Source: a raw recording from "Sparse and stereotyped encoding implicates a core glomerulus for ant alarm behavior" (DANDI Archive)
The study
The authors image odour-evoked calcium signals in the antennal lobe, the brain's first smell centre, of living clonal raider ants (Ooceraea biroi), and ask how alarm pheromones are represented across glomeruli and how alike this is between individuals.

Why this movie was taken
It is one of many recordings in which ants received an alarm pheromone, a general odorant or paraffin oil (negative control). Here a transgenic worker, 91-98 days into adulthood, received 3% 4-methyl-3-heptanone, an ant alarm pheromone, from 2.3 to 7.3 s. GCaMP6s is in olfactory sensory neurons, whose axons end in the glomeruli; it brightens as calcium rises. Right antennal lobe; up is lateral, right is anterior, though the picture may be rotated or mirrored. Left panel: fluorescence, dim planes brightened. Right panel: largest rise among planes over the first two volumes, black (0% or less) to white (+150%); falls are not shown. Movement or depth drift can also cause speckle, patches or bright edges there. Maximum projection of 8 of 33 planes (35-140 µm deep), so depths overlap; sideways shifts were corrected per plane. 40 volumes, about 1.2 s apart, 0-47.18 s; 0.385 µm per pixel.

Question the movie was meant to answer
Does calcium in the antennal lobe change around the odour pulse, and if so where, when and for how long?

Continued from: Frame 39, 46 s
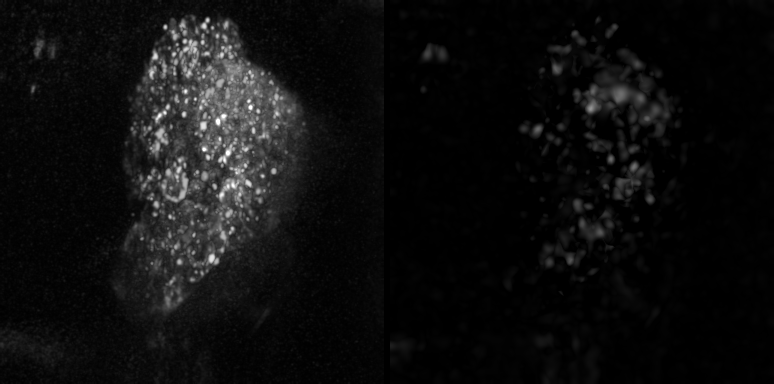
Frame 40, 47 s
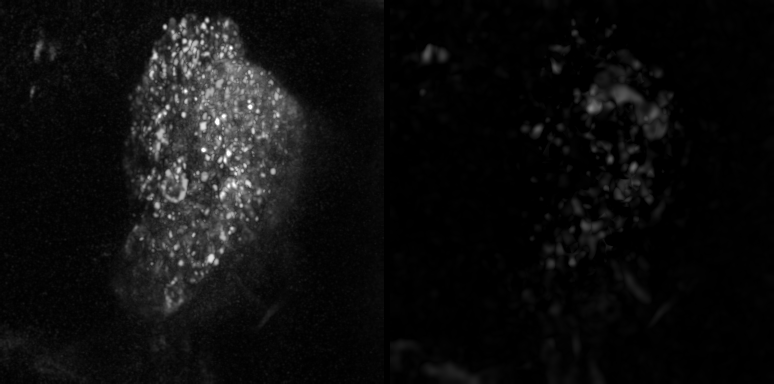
The recording ends about 40 s after the odour valve closed with the lobe nearly still for once, at a depth close to that of the last few seconds. The looped profile returns at the medial tip, tissue beyond the medial-posterior side rises again and the rod outside the lobe shows as a thin fragment, joined by a streak near the medial-anterior edge, so small movements of the surroundings continue.

The diffuse lateral-anterior patch loses its bright centre and becomes a curved band, while a rounded profile about 10 µm across emerges at its anterior end. This is near glomerular size, so spontaneous sensory activity is possible, but band and profile change together, which suggests neighbouring glomeruli being re-sliced. The whorl and mid-lobe spots largely hold.

Overall, one small group of axon terminals, at the lateral-posterior edge, probably rose and decayed with 4-methyl-3-heptanone, and the C-shaped patch is a less certain second. Broad, strong recruitment is unlikely here, but other sparse or weak input could be hidden by movement.

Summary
Olfactory sensory neurons send axons from the antenna into the antennal lobe. In insects generally, axons sharing a receptor converge on one glomerulus, where calcium entry drives transmitter release; GCaMP6s here reports that input. The lobe is already moving in depth before the odour, as a probable tracheal tube outside it comes and goes, and from 2 s apparent rises scatter across it as axon profiles rearrange. Within this, terminals near the lateral-posterior edge brighten by about 13% at 5 s, 2.5 s into the 4-methyl-3-heptanone pulse, peak near 18% at 10 s and fall below half by 13 s, with a weak tail to about 30 s. A C-shaped patch further medial and anterior rises from 7 s, peaks near 13 s and loses its prominence by 17 s. Other rises follow a slow depth drift, greatest at 23 s and partly reversed later, with faster movement on top. The lobe dims by about 6%, probably bleaching.

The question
Probably yes, at one small site and perhaps two. The lateral-posterior rise, about 10 µm across, starts during the pulse, is present at 5 and 10 s when the lobe is back near its pre-odour depth, and decays after closure at 7.3 s, so movement explains it poorly. The C-shaped patch is less certain because its outline changes with the slice and it re-forms later. Another trial in this ant and three other ants given this odorant show a lateral-posterior rise with similar timing, and the three other ants also show a medial-anterior one. A rise in roughly the same lateral-posterior region when this ant received isopropanol means it may not be specific to the pheromone, and paraffin oil was not compared. Broad recruitment looks unlikely, in line with a median of two to four responding glomeruli in related work (PMC11265976). Further weak input could be hidden, given a two-volume baseline and overlapping depths.

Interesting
1. The lateral-posterior terminals outlast the pulse by many seconds. Lingering odour or continued firing could sustain them. I am fairly confident of the rise, less of its slow tail, which depth drift could inflate. Repeated trials with paraffin oil, a calcium-insensitive second reporter and a measurement of odour at the antenna would test it.

2. The large rounded profile looks partly filled at 0 s but hollow later, and the C-shaped patch is hollow too. Sensory terminals may concentrate at a glomerular rim, as in some other insects. Confidence is moderate: the changing slice supports a shell, but its identity is unknown. Synaptic and projection-neuron labelling in high-resolution stacks would test it.

3. The lobe moves in both halves throughout, beginning before the odour, so startle need not be the cause. Gut, muscle or haemolymph pumping could drive it. I am confident of movement, not of its source or rhythm. Fast single-plane imaging with simultaneous video of the mouthparts and abdomen would test this.

